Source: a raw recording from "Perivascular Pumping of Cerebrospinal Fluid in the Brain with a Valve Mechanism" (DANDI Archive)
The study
The authors used two-photon microscopy to image penetrating branches of the middle cerebral artery in living mice, at two depths (0 and 100 µm). They ask how arterial wall motion could pump cerebrospinal fluid along the spaces around these vessels. Air puffs to the whiskers were used to study the blood-flow response to neural activity.

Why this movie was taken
It is one of many recordings made across several mice and both depths, and was not chosen for what it shows. The animal is a female C57BL/6JRj mouse, 87 days old, imaged at the deeper plane (100 µm, taken from the session name; the file's stock text says 0 µm). FITC dye in the blood makes vessel lumens bright, so lumen width reports diameter; the vessel wall and surrounding fluid are not labelled. The single grayscale panel shows the artery in cross-section as the round profile near the centre, with other vessels around it. Protocol timing: baseline 0-30 s, air puffs 30-60 s, no stimulus 60-89 s. Raw frames (about 113 per second) were averaged in groups of 57, giving 178 frames of 0.5 s, so heartbeat pulsation is not resolved. Contrast is fixed; motion and bleaching are uncorrected. Comb-like edges are a scan artefact. The scale is not recorded, and the picture may be rotated or mirrored.

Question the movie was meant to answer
Does the diameter of the artery's lumen change across the baseline, air-puff and post-stimulus periods, and if so, when and in which direction?

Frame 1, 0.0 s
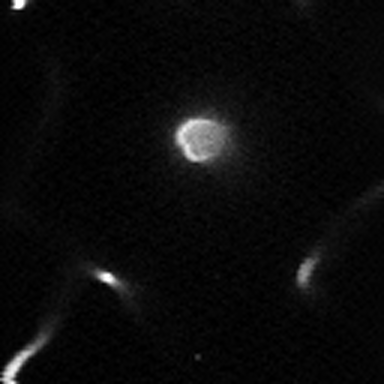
A penetrating arteriole, a branch of the middle cerebral artery, is carrying blood down into the cortex, and at 100 µm depth the imaging plane cuts it almost straight across. Its dye-filled lumen is the round profile; an endothelium, a ring of smooth muscle, the perivascular space and astrocyte endfeet should surround it, all unlabelled. The lumen's dimmer core and brighter rim probably reflect red cells, which exclude the plasma dye and flow along the axis, leaving a plasma-rich layer at the wall. The rim is strongest on one side, perhaps because the vessel is slightly tilted or dye lies unevenly along the wall. The thin segments farther out are probably capillaries passing through the plane, and the tissue next to the arteriole lacks them, as is typical around cortical arterioles.

Smooth muscle normally holds such a vessel partly constricted. In other work, whisker stimulation activates neurons whose signals relax this muscle within seconds, widening the lumen and raising flow; the moving wall could also displace fluid in the perivascular space. The air puffs from 30 to 60 s will test that here.

The arteriole is now at baseline, open and perfused, with a slightly flattened, indented outline on its brighter side. This lumen size is the reference; one frame cannot show whether its tone is steady.

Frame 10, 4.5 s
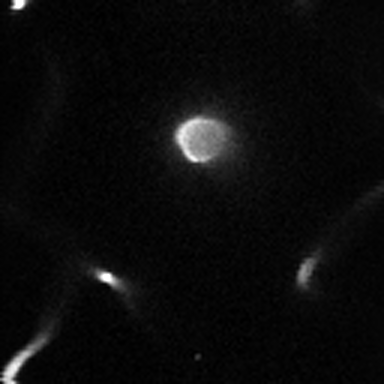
The arteriole relaxes slightly over these first seconds of baseline. Its lumen stays at one size until about 2.5 s, then grows by about 3% between 3 and 4 s and keeps the gain to 4.5 s, several times the frame-to-frame variation. The wall moves outward around nearly the whole circumference, and the small notch seen in the flattened flank at 0.0 s is smoothed away, though the flank itself stays flat. The neighbouring capillaries keep their positions, which argues against a sideways shift of the tissue, although a small change in focal depth could still alter the outline of a tilted vessel.

Smooth muscle has probably lost a little tone, letting blood pressure push the wall outward. No puffs have begun, so this is either spontaneous or the animal's reaction to the start of the recording; in other work, cortical arterioles at rest drift slowly in diameter (vasomotion). Later baseline frames must show whether the lumen keeps widening or returns.

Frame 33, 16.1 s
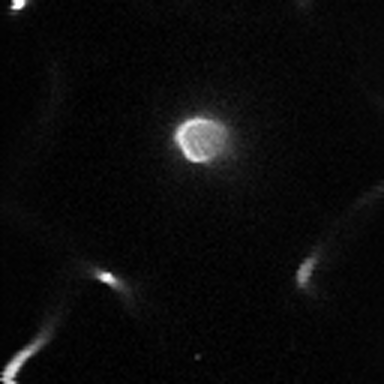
The arteriole holds its tone through the middle of the baseline: from 4.5 to 16.1 s its lumen keeps essentially the same width, drifting down by only about 1%. The early widening therefore did not continue, but it was not given back either. Smooth-muscle contraction and blood pressure are probably close to balanced, and any slow spontaneous vasomotion is too small to see clearly at this resolution, although this interval is long enough to include about one cycle of a roughly ten-second rhythm.

The bright flank stays flattened with no measurable change in shape, so nothing suggests that the muscle relaxes locally on that side. The capillaries stay in place and perfused. This steady lumen makes a useful pre-puff reference.

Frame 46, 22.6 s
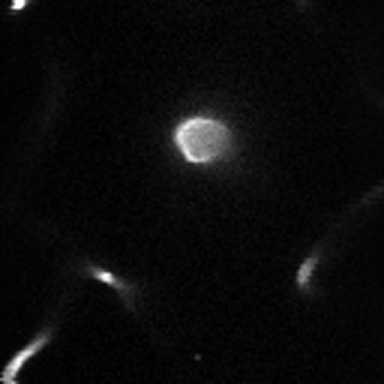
The arteriole gives up a little tone late in the baseline. From 16.1 to about 20 s its lumen keeps the same size, then by 22.6 s it is about 2% wider. The gain is spread over most of the wall, including the sharply defined bright flank, so it does not depend only on the blurred dimmer side. The flank remains flat. Smooth muscle has probably relaxed slightly; before any puff, such a small slow drift fits irregular resting vasomotion, although a slight change in depth could mimic it.

The nearby capillaries change a little at 22.6 s: one loses the faint part of its length while another shows more of its tail, and its bright segment jumps very slightly. Gain in one and loss in the other fits a slight change in tissue depth, perhaps from a small movement of the animal, better than a change in perfusion. The lumen remains a usable reference for the puffs starting at 30 s, with an uncertainty of about 2%.

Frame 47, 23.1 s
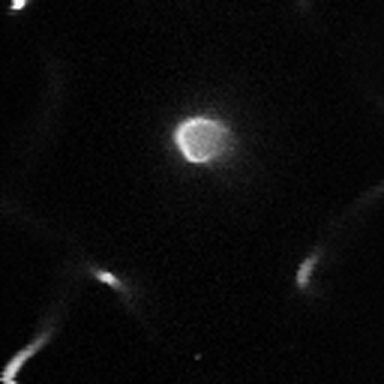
The arteriole keeps its tone over this half second. Its sharp, plasma-bright wall stays where it was at 22.6 s and the flattened flank keeps its shape, so the slight recent widening is held there, while the opposite, dimmer edge looks slightly less full. Because that edge is blurred, its retreat should not be read as constriction. Smooth muscle is probably still holding steady against blood pressure.

The capillaries change more than the arteriole. One regains a faint stretch of its length on one side of its bright segment, while the tail on the other side dims near that segment, and the bright part itself shifts only slightly. Such a quick partial reversal supports a brief tissue movement, perhaps from breathing or a small body movement, changing which part of each sloping capillary lies in focus. Passing red cells could also alter capillary brightness, but half-second averaging should smooth much of that out. The capillaries appear to remain perfused, and no puffs have begun.

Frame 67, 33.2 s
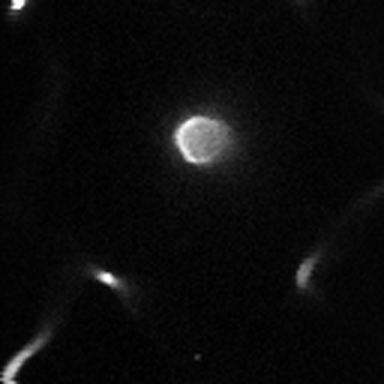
The arteriole begins to dilate about three seconds into the whisker puffs. Its lumen holds its late-baseline size through 29.7 s and, after puff onset, up to 32.2 s. It then widens by about 2% at 32.7 s and about 3% in all by 33.2 s, with the lower end of the flattened flank and the dimmer far side moving outward most. The bright flank's outermost point moves least.

The timing fits neurovascular coupling: in other work, activated neurons and their partners release signals that relax arteriolar smooth muscle within a few seconds, letting pressure push the wall outward. That mechanism is inferred here. The capillaries keep their bright segments almost in place, but one loses a faint stretch again, so a small depth shift could contribute. The gain is still close in size to earlier baseline drift; sustained or further widening during the puffs would make a real response more convincing.

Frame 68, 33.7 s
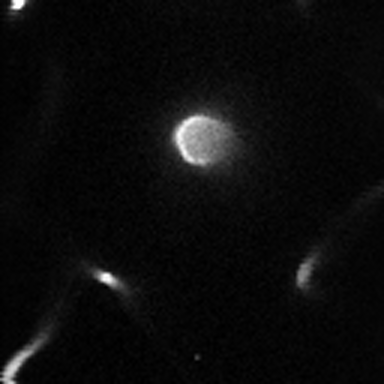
The arteriole is dilating: its lumen widens again within this half second, by about 3% averaged around the wall and by 5 to 6% across the two ends of the flattened flank, adding to the gain at 33.2 s. The bright flank moves outward too, though less than the rest, and the dimmer far side fills further. The capillaries' bright segments all shift very slightly in one direction, by much less than the wall moves, so a sideways tissue shift cannot explain a lumen growing on opposite sides, and a depth shift would explain only part of it. That strengthens the reading of a real response to the puffs.

Arteriolar smooth muscle is probably relaxing about 3 to 4 s after puff onset, as expected from neurovascular coupling, and blood pressure pushes the wall outward. The slightly uneven expansion could mean that the tissue resists more on one side, or that the vessel is tilted. An outward-moving wall should squeeze the perivascular space, but that fluid is unlabelled here.

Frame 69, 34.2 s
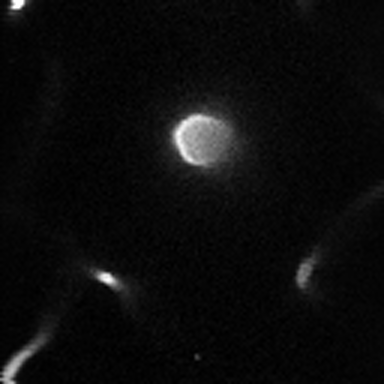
The arteriole keeps dilating about four seconds into the puffs, as fast as in the previous half second. Its lumen gains another 3 to 4%, and it is now about 10% wider than at rest. The wall moves outward around the whole circumference, the plasma-bright flank included, and the dimmer far side looks fuller and rounder. The gain at 33.7 s is therefore kept and extended, unlike the small drifts of baseline.

Movement on opposite sides fits a wall expanding all round better than a sideways shift, and weakens the suggestion that tissue holds back the bright flank. Smooth muscle is probably still relaxing under vasodilator signals from active neurons and their partners. The capillaries' bright segments stay almost in place while their faint tails change a little, so a small depth shift may contribute, but several successive steps in one direction since 32.7 s make a real dilation secure.

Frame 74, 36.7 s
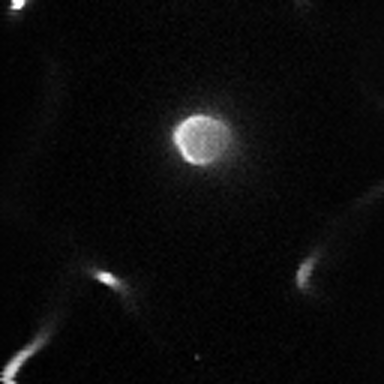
The arteriole stops dilating and begins to give back a little of its gain, although the puffs continue. Its lumen keeps about the 34.2 s width until roughly 35.7 s. By 36.2 to 36.7 s it is perhaps 3% narrower across its sharply defined wall, with both ends of the flattened flank drawn slightly inward and the flank straighter again. The bright flank's outermost point barely moves, and the far side's blurred edge is too uncertain to measure.

Smooth muscle has probably stopped relaxing and may be regaining some tone. In other work, responses to sustained whisker stimulation can peak early and then sag as neurons adapt, but a spontaneous fluctuation on top of the response could look the same. The capillaries' bright segments stay put while their faint tails vary, so a small depth shift may contribute. The loss is close to measurement noise, so later puff frames must show whether dilation resumes, holds or fades.

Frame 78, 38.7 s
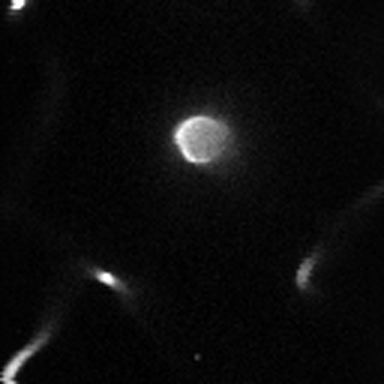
The arteriole is constricting again while the puffs continue. The loss that began at about 36 s was therefore not a brief dip. Its lumen narrows step by step from 37.2 s to be 4 to 5% smaller by 38.7 s, and the wall draws inward all round, with the bright flank's outermost point moving in about as far as the ends of the flattened stretch.

Together with the earlier 2 to 3%, this removes about two thirds of the gain since 32.7 s; the lumen is still some 3 to 4% wider than before the puffs. Smooth muscle is probably regaining tone, more slowly than it relaxed, as vasodilator signals weaken through neuronal adaptation or feedback. Slow vasomotion could produce a similar rise and fall, so one cycle does not prove that the puffs caused it. The capillaries' bright segments stay almost in place, arguing against a sideways tissue shift.

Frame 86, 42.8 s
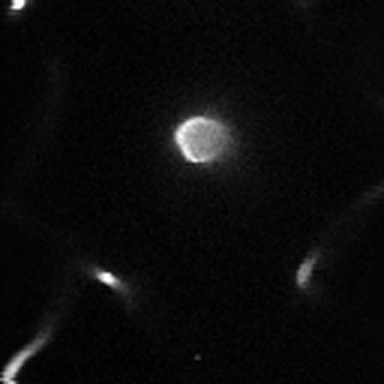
The arteriole finishes constricting and settles at its pre-puff size, although the puffs continue. From 38.7 to 42.8 s its lumen loses about 3% more, gradually and with the wall drawing inward all round. Most of this loss comes before about 41 s, after which the width is steady to within the frame-to-frame variation. The flattened flank moves in with the rest and keeps its shape.

Smooth muscle has probably regained its resting tone and again balances blood pressure, so the widening that began at 32.7 s looks like an early response lasting several seconds rather than a dilation sustained by the puffs. Neuronal adaptation or vascular feedback could explain this, but a single spontaneous fluctuation remains possible. The lumen has not widened again so far, which gives no support for a regular vasomotion rhythm. The capillaries' bright segments stay in place, so tissue movement is probably small.

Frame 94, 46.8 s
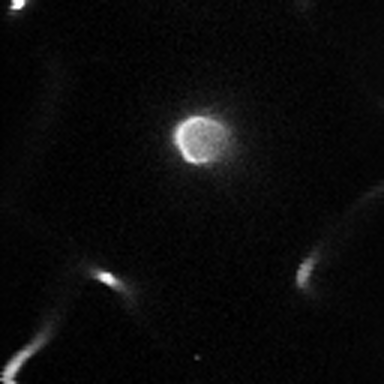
The arteriole holds its resting size for most of this interval, midway through the puffs, then begins to widen again. From 42.8 to 45.8 s its lumen shows no net change. At 46.3 s it is about 2% wider and at 46.8 s about 4% wider, with the wall moving outward all round, the bright flank as much as the lower end of its flattened stretch.

Smooth muscle has therefore probably kept its regained tone for several seconds and is now starting to relax. Two successive steps in the same direction, larger than the variation of the preceding seconds, make this more than flicker. Continuing puff-evoked signals, a change in arousal or spontaneous vasomotion could each be responsible. One capillary's faint tail also lengthens slightly while the bright segments stay almost in place, so a small depth shift may contribute. If the lumen keeps widening, the earlier dilation would not be the only one during the puffs.

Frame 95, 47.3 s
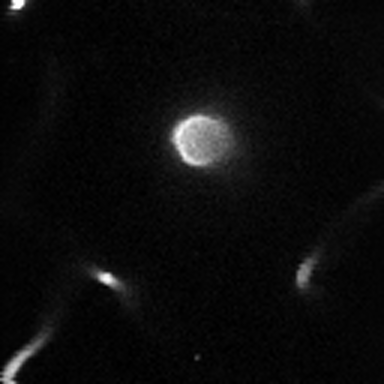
The arteriole is dilating a second time, about 17 s into the puffs. Its lumen widens by 5 to 6% in this half second, the largest single step so far, on top of the gain since 46.3 s. The wall moves outward on all sides: both ends of the flattened flank, the bright flank itself and the blurred far side. The capillaries' bright segments shift together by a small fraction of the wall's movement and their tails change only slightly, so neither a sideways shift nor a small depth change explains this.

Smooth muscle is probably relaxing around the whole circumference, letting pressure push the wall out. The puffs were already under way, so their onset is unlikely to be the direct trigger. In awake mice, 30 s of whisker stimulation can evoke an early dilation followed by a later phase that depends partly on astrocyte calcium [PMC9780254]; a burst of arousal or whisking, or irregular vasomotion, would also fit. The earlier picture of a single brief response is therefore incomplete.

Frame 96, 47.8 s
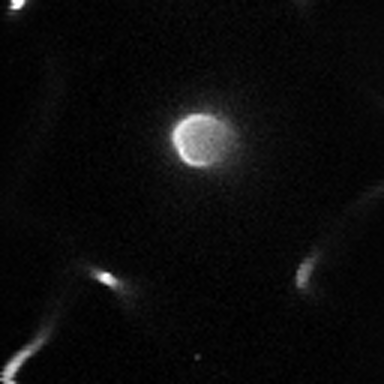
The arteriole keeps dilating, only slightly more slowly than in the previous half second. Its lumen gains about another 4%. The two ends of the flattened flank move apart and the plasma-bright flank moves outward nearly as far, becoming rounder as it does, while the blurred far side moves least. The gain at 47.3 s is thus kept and extended, so this is a sustained widening rather than flicker.

Smooth muscle is probably still relaxing around the circumference, and a flattened wall that rounds out as the lumen fills is what blood pressure would do to a less contracted vessel. Continued outward wall motion should further squeeze the unlabelled perivascular space. The capillaries' bright segments shift slightly, all in one direction and by much less than the lumen grows, so tissue movement explains little of this. The trigger remains open: ongoing puff-evoked signals, arousal or whisking, and spontaneous vasomotion all still fit.

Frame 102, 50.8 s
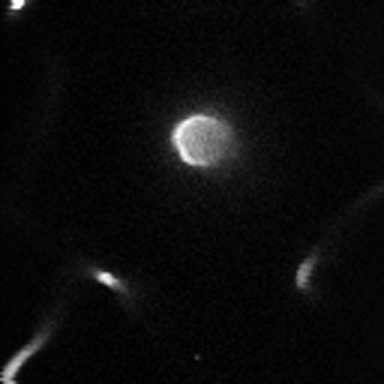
The arteriole completes its second dilation, then begins to constrict slowly, although the puffs continue. Its lumen gains a last 1 to 2% to reach a peak at 48.3 s, about 16% wider than at rest, and holds it to about 49.3 s. It then narrows by 3 to 4% by 50.8 s as the wall draws inward. The flattened flank is roundest at the peak, when the lumen is almost circular.

Smooth muscle is probably regaining tone, but only a minor part of the second gain is lost so far. This repeats the first cycle's pattern of quick widening, brief plateau and slower narrowing, as expected if relaxation is triggered abruptly and tone recovers gradually. Two such rises about 14 s apart could be slow vasomotion, an early and a late phase of the puff response, or separate bursts of evoked or arousal-related activity. The capillaries' bright segments stay almost in place; one tail lengthens slightly, so a small depth shift may contribute.

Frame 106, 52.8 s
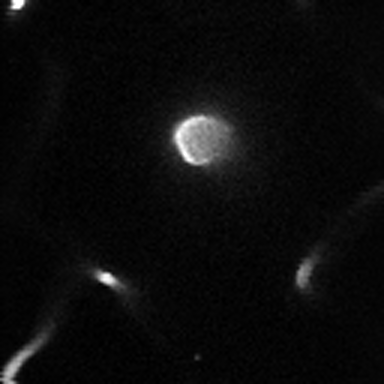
The arteriole keeps constricting while the puffs continue, giving back more of its second dilation. Its lumen narrows by another 4 to 5% between 50.8 and 52.8 s, in a run of small steps rather than one jump. The plasma-bright flank draws inward with the rest of the wall, and its flattened stretch looks straighter. The blurred far side still gives no reliable measure.

The narrowing has continued from about 49.3 s, so smooth muscle is probably regaining tone gradually against blood pressure, and about half of the second gain is now gone. The contrast with the rapid widening at 47 s again fits quick relaxation followed by slower recovery. Because narrowing starts before the puffs end, stimulus offset cannot be its cause; fading vasodilator signals or the falling phase of vasomotion both remain possible. The capillaries' bright segments stay almost in place, though one faint tail extends farther, so a small depth shift may contribute.

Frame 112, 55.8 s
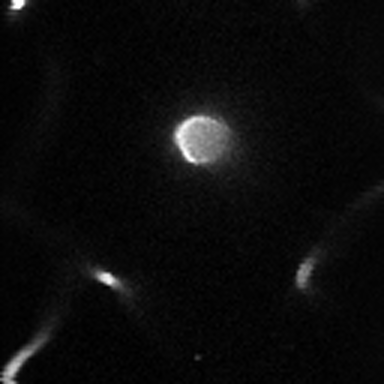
The arteriole keeps regaining tone late in the puffs, more slowly than a few seconds earlier. Between 52.8 and 55.8 s its lumen loses about another 3%, with no abrupt step, and remains some 3 to 4% wider than before the second dilation. The wall draws inward over most of its circumference, with the bright flank's outermost point moving in as much as the ends of the flattened stretch, which looks straighter again. The far side looks a little better defined by 55.8 s, and its faint outer fringe is reduced, which could be slight narrowing or a change in focus.

Smooth muscle has probably regained most of the tone lost at 47 s but has not yet reached balance with blood pressure; the slowing fits a recovery that tails off gradually. One capillary gains a faint stretch on one side of its bright segment and loses some on the other, while the segment stays put, so a small depth shift may account for part of this. No third dilation has appeared, although the puffs continue.

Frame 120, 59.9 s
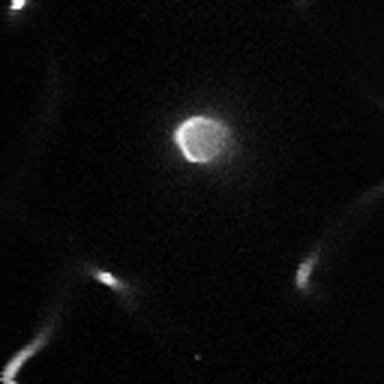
The arteriole keeps regaining tone slowly through the last seconds of the puffs, so its second dilation is spent before the stimulus stops. From 55.8 to 59.9 s its lumen narrows by 3 to 4%, with no single step standing out, and it reaches the size it had before that dilation. The wall draws inward around most of the circumference, least at the bright flank's outermost point, and the flank keeps its flattened shape. The blurred far side gives no reliable shift.

Smooth muscle is probably still contracting gently against blood pressure as it approaches its resting tone. Narrowing has lasted about 10 s, against roughly 2 s for the widening, again fitting quick relaxation and slow recovery. The capillaries' bright segments hold position and only their faint tails vary, so a small depth shift may contribute. Because the vessel is already narrowing, further constriction after 60 s could not be credited to puff offset alone.

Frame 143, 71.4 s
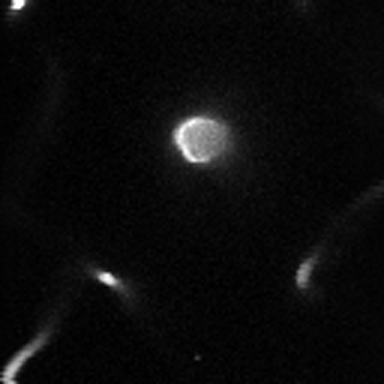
The arteriole stops constricting once the puffs end and holds its tone through the first 11 s without stimulation. From 59.9 to 71.4 s its lumen keeps the same width across the sharply defined wall to within about 2%, with no directional trend. The lower part of the flattened flank looks marginally more indented at 71.4 s, as it did early in the baseline, but that is within frame-to-frame variation. The capillaries' bright segments stay in place.

Smooth muscle has probably finished recovering from the second dilation and again balances blood pressure, with neither a widening at puff offset nor a clear constriction below this level. A regular rhythm with the earlier spacing of about 14 s would have brought another dilation near 61 s, and none appears, so steady vasomotion becomes less likely. Both clear dilations so far fall within the puffs, which favours a link to stimulation or the arousal it caused, although one trial cannot exclude chance spontaneous events.

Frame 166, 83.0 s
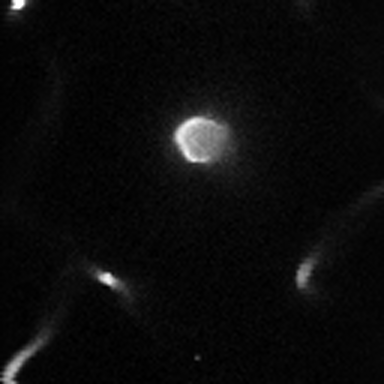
The arteriole shows no dilation in most of the remaining unstimulated period, only a shallow dip in size. From about 72 s its lumen narrows gradually by about 2%, is smallest near 77.5 s, and is back to its earlier width by about 80.5 s; at 83.0 s it matches 71.4 s. The flattened flank stays flat. At 83.0 s the dimmer far side looks a little more angular and less full along its lower part, but that edge has been unreliable throughout, so it should not be read as constriction. The capillaries' bright segments stay in place, with only slight changes in their faint tails.

Smooth muscle has probably tightened and relaxed slightly around its resting tone, a drift no larger than those of the baseline, although a small depth change could contribute. About 23 s after the last puff there is no third dilation and no sustained delayed constriction. That is longer than the 14 s between the two dilations, further weakening regular vasomotion as their cause. Puff-evoked signals or arousal during the puffs fit better, but irregular spontaneous events cannot be excluded from one trial.

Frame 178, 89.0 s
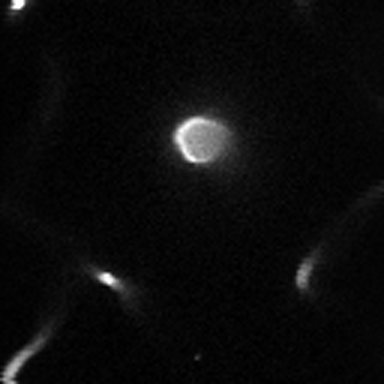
The arteriole holds its tone to the end of the recording, so the unstimulated period passes without another dilation or a clear delayed constriction. From 83.0 to 89.0 s its lumen stays the same width across the sharply defined wall to within about 2%. The dimmer far side looks rounder and fuller again at 89.0 s, so its angular shape at 83.0 s was not constriction. The capillaries' bright segments stay in place while their faint tails vary, consistent with a slight depth shift.

Smooth muscle is probably still balancing blood pressure. Over the whole trial, the lumen was nearly steady at baseline, widened briefly at about 32 to 36 s and more strongly from about 47 s, then narrowed slowly before the puffs ended and stayed steady. Relaxation driven by puff-evoked activity or arousal fits this best, but one trial cannot separate those from irregular spontaneous dilation, and the fluid itself was never visible.

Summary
Smooth muscle sets the width of this penetrating arteriole by contracting against blood pressure. In other work, signals from active neurons relax it, raising local flow. Here the lumen drifted by only 2 to 3% in the baseline: it widened slightly at 3 to 4 s and again after 20 s. From 32.7 s, about 3 s into the puffs, it widened by roughly 10% within 2 s, then narrowed from about 36 s and was back at its pre-puff size by 42.8 s. A larger dilation began at 46.3 s and peaked at 48.3 to 49.3 s, about 16% above rest. Tone then returned over about 10 s: the lumen was still clearly wide at 52.8 s but had recovered by 59.9 s, before the puffs stopped. It then stayed nearly steady to 89.0 s, apart from a shallow dip of about 2% near 77.5 s. Smooth muscle probably relaxed quickly and regained tone slowly. Such wall motion should displace perivascular fluid, but the fluid, wall and neural activity were not visible.

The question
Yes, the diameter changes: the movie shows two dilations during the puffs, each followed by narrowing that began while the puffs continued. Baseline is nearly steady, and no dilation or sustained constriction follows the puffs. Compare 29.7, 34.7, 42.8, 48.3, 52.8, 59.9 and 89.0 s. The direction and timing are clear; the cause is only partly answered. In five other recordings of the same protocol, including other mice, the artery also began its first dilation at about 33 s, which ties the first response to the stimulus or the arousal it caused. Later dilations vary in number and timing between recordings, so the second one here is less securely linked to the puffs. The lumen at 89.0 s is about 5% wider than at 0.0 s, but the first 3 s were the narrowest of the whole recording; against 23 to 30 s it is only about 1% wider, so tone essentially returned. Neighbouring capillaries drift slightly during the movie, so differences of 1 to 2% could reflect tissue movement.

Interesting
1. The later dilation, about 16 s into the puffs, was larger than the first. Four of five other recordings show at least one further dilation during the puffs, and one shows none. It could be a late phase of the response to sustained stimulation, which in awake mice depends partly on astrocyte calcium [PMC9780254], or a burst of whisking or arousal. I am confident it occurred, but not of its cause. Repeated trials with whisker and pupil tracking, and neuronal and astrocyte calcium imaging, would test this.

2. Each dilation took about 2 s, but recovery took roughly 6 to 10 s. Unequal speeds might make outward and return flow of perivascular fluid differ. In simulations, dilation exchanges fluid with the subarachnoid space but wall motion drives little directional flow [PMC7441569]. The asymmetry is fairly certain, its effect on fluid a guess. Fit rates across many events and track labelled perivascular fluid or particles.

3. The flattened, plasma-bright flank rounded out at the peak of the second dilation and flattened again as tone returned. Relative to the tissue, its outermost point moved about half as far as the opposite wall in the first dilation and about three quarters as far in the second. The neighbouring capillaries shifted slightly, all in one direction, in step with both dilations, so the vessel seems to move the tissue or move with it. Uneven wall stiffness or tissue support could explain this, but vessel tilt or a body movement could too. I have low confidence in a mechanical cause. Depth stacks with labelled smooth muscle, endfeet and tissue landmarks would help.

